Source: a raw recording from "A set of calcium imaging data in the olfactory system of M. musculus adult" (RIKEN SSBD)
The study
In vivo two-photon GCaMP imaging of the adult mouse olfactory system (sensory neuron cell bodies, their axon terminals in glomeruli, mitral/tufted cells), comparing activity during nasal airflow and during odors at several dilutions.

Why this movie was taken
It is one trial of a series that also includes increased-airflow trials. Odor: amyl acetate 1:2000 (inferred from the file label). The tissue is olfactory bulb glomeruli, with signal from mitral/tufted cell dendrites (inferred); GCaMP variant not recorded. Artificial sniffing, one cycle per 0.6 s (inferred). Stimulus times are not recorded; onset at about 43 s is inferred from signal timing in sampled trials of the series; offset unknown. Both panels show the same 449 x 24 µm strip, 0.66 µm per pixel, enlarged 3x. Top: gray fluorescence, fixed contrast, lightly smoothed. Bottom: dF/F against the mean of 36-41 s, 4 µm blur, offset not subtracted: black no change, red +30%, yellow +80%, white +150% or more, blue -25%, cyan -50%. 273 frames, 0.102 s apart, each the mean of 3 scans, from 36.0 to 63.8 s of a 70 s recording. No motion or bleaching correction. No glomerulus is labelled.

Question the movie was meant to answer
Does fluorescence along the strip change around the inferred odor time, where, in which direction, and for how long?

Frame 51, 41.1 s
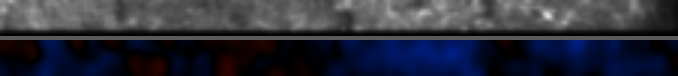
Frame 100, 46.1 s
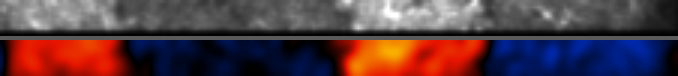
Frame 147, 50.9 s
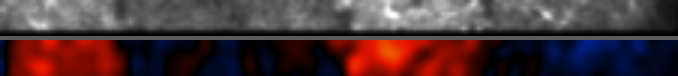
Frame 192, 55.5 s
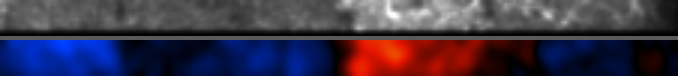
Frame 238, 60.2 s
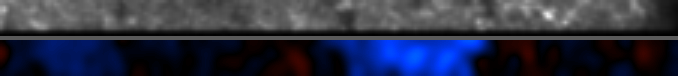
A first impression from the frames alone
The odor-period phase shift may be an inversion: airflow excites before odor but interrupts the tonic response during odor. Seen: this glomerulus crests together with the opposite end before odor and nearly opposite to it during odor, with the swing riding on a sustained elevation. By the notes' trace values, the shifted crests continue for about three sniffs after the probable odor end (55.5, 56.1, 56.75 s). Inference: a shift near half a cycle at one sniff rate cannot separate a longer delay from a sign flip. If odor stays bound or retained while each sniff recruits inhibition or clears odor, tonic calcium would dip when airflow used to raise it. Persistence after the shutoff elsewhere suggests the phase does not need fresh odor supply, although odor offset is not recorded.

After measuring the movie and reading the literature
Odor shifts one glomerulus's sniff rhythm over half-cycle
In one recording, when odor arrives, one smell-processing unit in the mouse brain stops brightening in step with its neighbor at each sniff and brightens about 0.35 seconds later in the cycle, and the shape of the swings looks more like a late response to each sniff than like the old rhythm turned upside down.

The tests that would settle the mechanism (a second sniff rate, an omitted sniff, imaging of the inputs) cannot be run on these movies, and the odor effect rests on one glomerulus in one trial.

What is seen: mitral/tufted dendrites brighten with every artificial sniff before odor, and the glomerulus between the two gaps (G3) and its right neighbor (G4) crest within 20 ms of each other. During amyl acetate G3 rises and its crest moves from 0.208 to about 0.555 s in the 0.598 s cycle. This holds in 16 of 16 odor cycles and 5 of 5 just after, against 0 of 11 before and none in the left-end glomerulus (G1) or G4. Motion, display curve and 3-scan averaging cannot produce it, since neighbors in the same frames do not shift. Increased airflow in the same strip shifts G3 in 0 of 16 cycles.

The reader proposed an inversion, in which airflow excites before odor but interrupts a sustained response during it. The reader is right that one sniff rate cannot formally separate this from delay. The evidence leans to a late excitation. The waveform keeps its harmonic relation (236, then 233 degrees; a mirror image predicts 56), and a delayed copy beats an inverted one in all four windows tested, while the same test recognizes an artificially inverted trace. On the first odor sniff G3 rises about half a second after G1, before any elevation exists to interrupt. The shifted phase outlasts the elevation.

Measurements against: an inverted copy still explains about 91% of variance; simulation shows a dip of another duration could look the same; the second harmonic weakens; the first-sniff lag (0.5 s) exceeds the steady lag (0.28 s); the swing is small in the first second and a half, and G4 is suppressed during odor. I put delay at 60%, inversion at 22%, and advance or cell-type handover at 13%.

After the probable odor end, G3's swing stays nearly full to 56 s and then fades, turning back toward the airflow angle after 60 s. Residual odor would suffice (compare); it does not show that the phase is independent of odor supply.

The probable source paper, on mechanosensory phase coding (cited), could not be opened and may already report the shift. The nearest opened paper describes odor phase advances of putative mitral cells by about 60 ms; inspiratory suppression during odor is also known. What remains is a single-glomerulus example of a near-antiphase shift persisting several sniffs: a new case of a known kind, with its cause untested.

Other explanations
1. Inversion: airflow-linked inhibition or odor clearance notches a sustained response. About 22%. For: near-antiphase on an elevation; 91% of variance with 45 ms lag; G4 suppression; odor can produce inspiration-suppressed mitral/tufted patterns. Against: points 1-5. A dip of different duration survives.

2. Phase advance by about 0.25 s, or a handover between cell types in the glomerulus. About 13%. For: 0.35 s late equals 0.25 s early at one rate; putative mitral cells advance with odor. Against: the first odor response is late; the published mean advance is about 60 ms.

3. Neuropil spill, motion, focus, averaging or display. Under 3%. The 3-scan averaging (0.102 s) and the smoothing act equally before and during odor and on neighbors that do not shift; checks exclude motion, the display curve and either panel. They do blur waveform detail, which limits the delay-inversion test.

4. Sniff period or device shift. Under 2%. G1 and G4 keep phase.

Post-odor persistence: residual odor is simplest; small post-odor transients were attributed to incomplete clearance in artificial-inhalation work. Odor offset is inferred from G1.

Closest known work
Nearest opened: PMC7378796. Same: odor changes sniff-locked timing; putative mitral cells shift phase. Differs: an advance (269 to 207 ms), single-cell spikes. Left as new against it: one whole glomerulus going near-antiphase to its own airflow rhythm and staying so for several sniffs after the probable odor end.

Iwata et al. 2017 (no PMC id, not opened): probable source, may already contain this.

PMC6597857 (opened): same: GCaMP, artificial inhalation, latencies varying by cell and odor; inhalation-linked suppression rare (2-9%). Differs: 0.25 Hz inhalation, few clean-air responses.

PMC8578712 (opened): same: inhalation-linked calcium can be delayed by about 255 ms. Differs: only after receptor block.

PMC8059884 (opened): same: glomerulus- and odor-specific input latencies; tonic glutamate signals. Differs: no airflow-to-odor phase flip in the passages read.

PMC3432043 (opened): same: odor can produce inspiration-suppressed patterns, a precedent for inversion. Differs: rat intracellular recording; example cells had no prior oscillation.

PMC5179112 (abstract only): respiration-linked excitation then inhibition.

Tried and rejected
- Motion, display or blur as cause: rejected.
- Sniff period change: rejected.
- General effect of raised activity: rejected for airflow, which raises G3 without moving its crest.
- Harmonic-angle test as decisive: downgraded after simulation.
- My first wording that the swing is constant throughout odor: corrected; it is small in the first second and a half.
- Vector fits at 43.4-44.6 s as evidence of how the phase turned: not used, the onset transient contaminates them.
- Ten literature searches found no opened paper with this airflow-to-odor antiphase change.

